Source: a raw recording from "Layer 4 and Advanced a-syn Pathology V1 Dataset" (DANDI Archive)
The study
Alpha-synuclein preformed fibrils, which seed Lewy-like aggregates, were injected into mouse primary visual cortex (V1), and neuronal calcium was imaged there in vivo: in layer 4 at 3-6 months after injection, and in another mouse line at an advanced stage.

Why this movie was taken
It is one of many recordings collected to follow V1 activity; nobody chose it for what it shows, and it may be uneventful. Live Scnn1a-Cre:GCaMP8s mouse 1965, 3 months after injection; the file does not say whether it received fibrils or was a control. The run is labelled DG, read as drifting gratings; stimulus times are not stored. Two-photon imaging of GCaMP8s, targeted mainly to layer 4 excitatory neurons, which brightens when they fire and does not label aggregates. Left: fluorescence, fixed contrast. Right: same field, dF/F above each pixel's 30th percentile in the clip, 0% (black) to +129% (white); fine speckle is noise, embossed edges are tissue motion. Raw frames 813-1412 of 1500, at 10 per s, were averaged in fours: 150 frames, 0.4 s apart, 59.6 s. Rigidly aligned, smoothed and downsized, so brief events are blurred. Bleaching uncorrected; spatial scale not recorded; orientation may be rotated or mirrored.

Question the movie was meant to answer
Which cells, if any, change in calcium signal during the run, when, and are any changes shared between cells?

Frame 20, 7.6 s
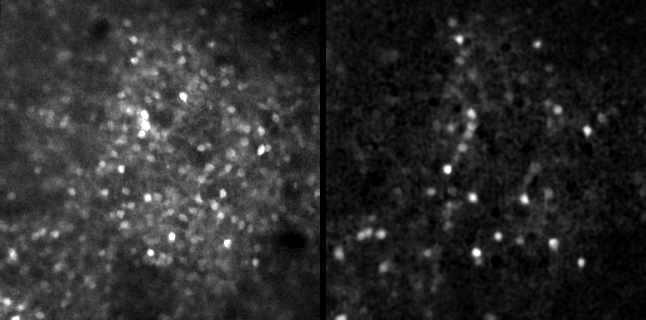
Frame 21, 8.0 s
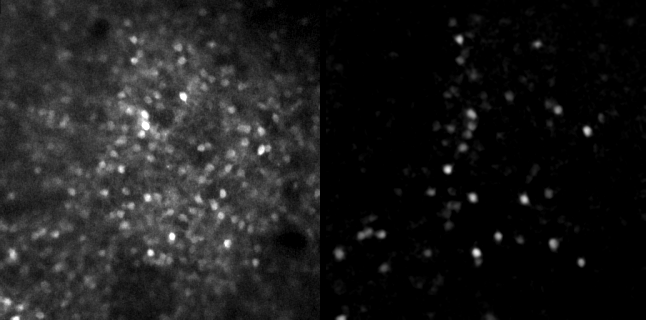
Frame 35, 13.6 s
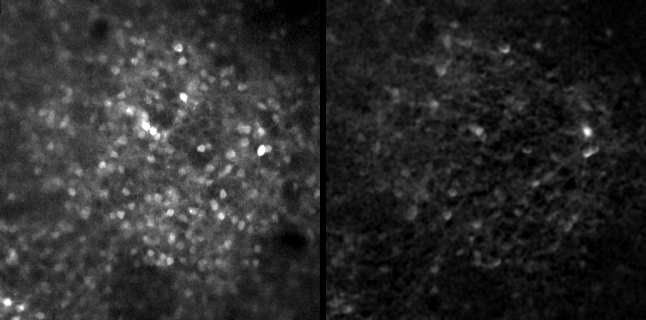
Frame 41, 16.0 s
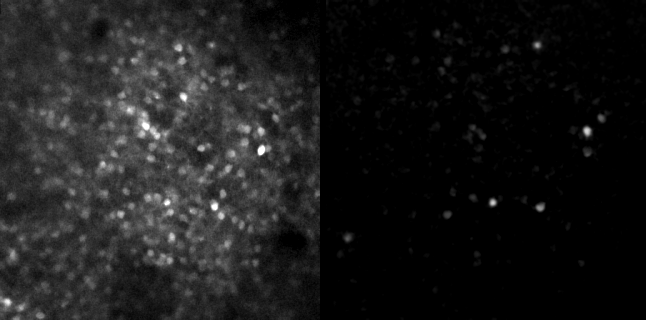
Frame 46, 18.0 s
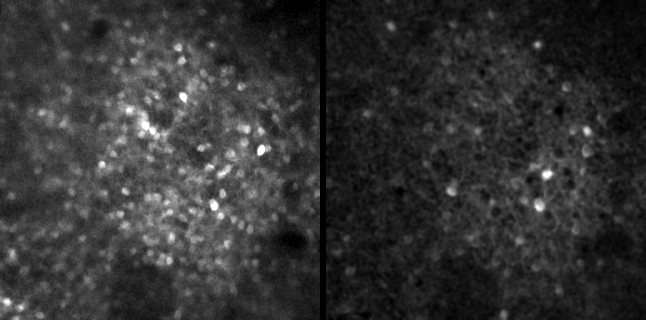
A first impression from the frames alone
Nearly the same ensemble configuration reappears 24 s later, about six beats of the neuropil rhythm. Seen in frames: the set standing above a dark background at 32.0 s closely matches the set at 8.0 s. By eye, about ten somata in the close-up coincide, including the whole row beside the central dark patch. The row is prominent late in both epochs (6.8-8.4 s and 30.4-32.0 s), as neuropil falls. The notes report more reuse than expected by chance, but not that these two snapshots lie 24.0 s apart, close to six 4 s beats. Inference: a stimulus list that repeats about every six presentations, or one grating condition shown twice, could recall the same tuned group in the same phase of the beat. Against a rigid repeat, some members return after only about 20 s (4.8 to 25.2 s), the second epoch lasts longer, and 56.0 s, a further 24 s on, shows a different set. An arousal bout or an internally generated assembly therefore remains possible. Similar tissue displacement in both epochs is the main artefact concern.

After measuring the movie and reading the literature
Same cells brighten in two brain-movement bouts
In a mouse's visual cortex, 20 of the 30 cell-sized spots that brightened most in one bout brightened again about 22-24 seconds later, and both bouts came with a shift of the brain image, so a change in the animal's state is the likeliest but untested cause.

The tests that would decide the cause cannot be run: there is no running, pupil or stimulus record, and only 60 of 150 s are available.

A group of cells does return. Of the 30 cell-sized regions that brightened most in the first epoch, 20 brighten again in the second, against 13% of all 399; no equal window after 34 s has more than 3. Using only frames with the tissue nearly in place it is still 20 of 30, and choosing from the second epoch gives 19 of 30. The snapshots at 8.0 and 32.0 s share 11 regions against 1.5 expected, and spacing the regions apart does not remove this. Yet 18 of 29 and 9 of 20 are not shared and the frame correlation is 0.33-0.39, so 'nearly the same' is too strong.

The interval is unsettled. The group's mean trace, neuropil and image displacement realign at about 22 s, but the spatial pattern, after removal of the global signal, aligns best at 24.0 s. A 4 s pulse is present, probably stimulus-driven, but patterns six pulses apart show no significant excess here or in five other movies; with nine pairs per movie the test is weak.

Movement accompanies 2 of 2 epochs. The image shifts 2-3 px near 4 s and 26 s and less than 1 px elsewhere, with the two largest neuropil surges. I infer running or arousal, at about 60%. Against this, the motion-similarity link loses significance at stricter cut-offs (p=0.061), smaller movements recruit nothing, and 4 of 5 other movies show no such link; the one that does, from the same mouse, suffers focus loss.

Movement probably does not fake the match. At both snapshots the tissue is back within about 0.4 px, displacement-matched frames lack the pattern, and median contrast of stably bright cells is unchanged. But about a tenth of those cells dim in the epochs and none in quiet, so mild defocus is present. Frame averaging could blur onsets but not create a return; slow baseline drift and the choice of excerpt could exaggerate it.

The nearest work opened already predicts this. Locomotion raises excitatory responses in V1 layers 2/3 and 4 during visual stimulation (PMC5030095), and most cells keep a characteristic locomotion correlation for two weeks (PMC5289925). The record reports nothing on it and no paper was found. What remains is one instance, in one mouse and two bouts. One grating shown twice remains possible.

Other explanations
1) One grating shown twice, alone or with arousal gain: about 0.15. For: a clear 4 s beat; the lag could be six beats. Against: activity outlasts one beat; both epochs carry movement. Not testable without the log. 
2) Fixed list repeating every six beats: about 0.08. For: 24.0 s after global removal. Against: no lag-6 excess here or in 5 movies; lag-6 beat pairs here range -0.42 to 0.26; 22 s by three other measures. Test has low power. 
3) Displacement or focus change producing the match: about 0.12. For: high-pass match to the mean image falls to 0.89; 9% and 12% of non-ensemble structural cells fall below 0.8 contrast in still frames of the epochs against 0% in quiet, so mild defocus is present. Against: displacement at frames 21 and 81 is within about 0.4 px; 30 displacement-matched frames correlate -0.24 with frame 21 and 14 correlate -0.03 with frame 81 (maxima 0.30 and 0.24); median structural contrast is 1.00 and 0.99; cells start at different times. 
4) Internal assembly unrelated to movement or stimulus: about 0.05. Disease effect cannot be judged: injection status unknown.

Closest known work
Nearest: PMC5030095 (opened, passages). Two-photon imaging of mouse V1 layers 2/3 and 4; locomotion raises excitatory responses during visual stimulation, with no significant layer difference. Same: area, layer, method, state-linked rise. Differs: running measured; no fibril study; no test of the same cells returning from bout to bout in the passages read. PMC5289925 (opened, passages): most putative excitatory V1 cells have a characteristic locomotion correlation, stable over 14 days, which predicts the same cells returning. Differs: running measured, days rather than seconds. PMC8376248 (opened, passages): V1 layer 2/3 ensembles lasting weeks in mice free to run. PMC7318612 (abstract only): axial motion artefacts. PMC8643497 (abstract only): cortical dysfunction in an alpha-synuclein model. What is left as new: only this instance in a Scnn1a-Cre:GCaMP8s mouse, without behaviour.

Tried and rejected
Chance and neighbouring ROIs: thinned ROIs with label permutation still give 10 against 1.4; independent circular shifts reach 0.15 against 0.39, though that null ignores shared population events. Display: values were measured from the left panel with gamma undone, not only from the thresholded right panel. Saturation: 15 of the 30 strongest ROIs touch clipped pixels; recurrence survives without them. Averaging four raw frames blurs onsets and hides order within 0.4 s; it cannot create a return 22-24 s later. Excerpting 60 of 150 s could make two bouts look special. Drift: baseline pattern changes after about 35 s, inflating early-early similarity; but epoch 1 resembles the quiet early frames little (-0.03) against 0.15 for epoch 2 in still frames. Epoch-averaged patterns correlate only 0.21 and rank at the 96.7th percentile of window pairs, against a stronger claim. Rigid replay of order: not found.

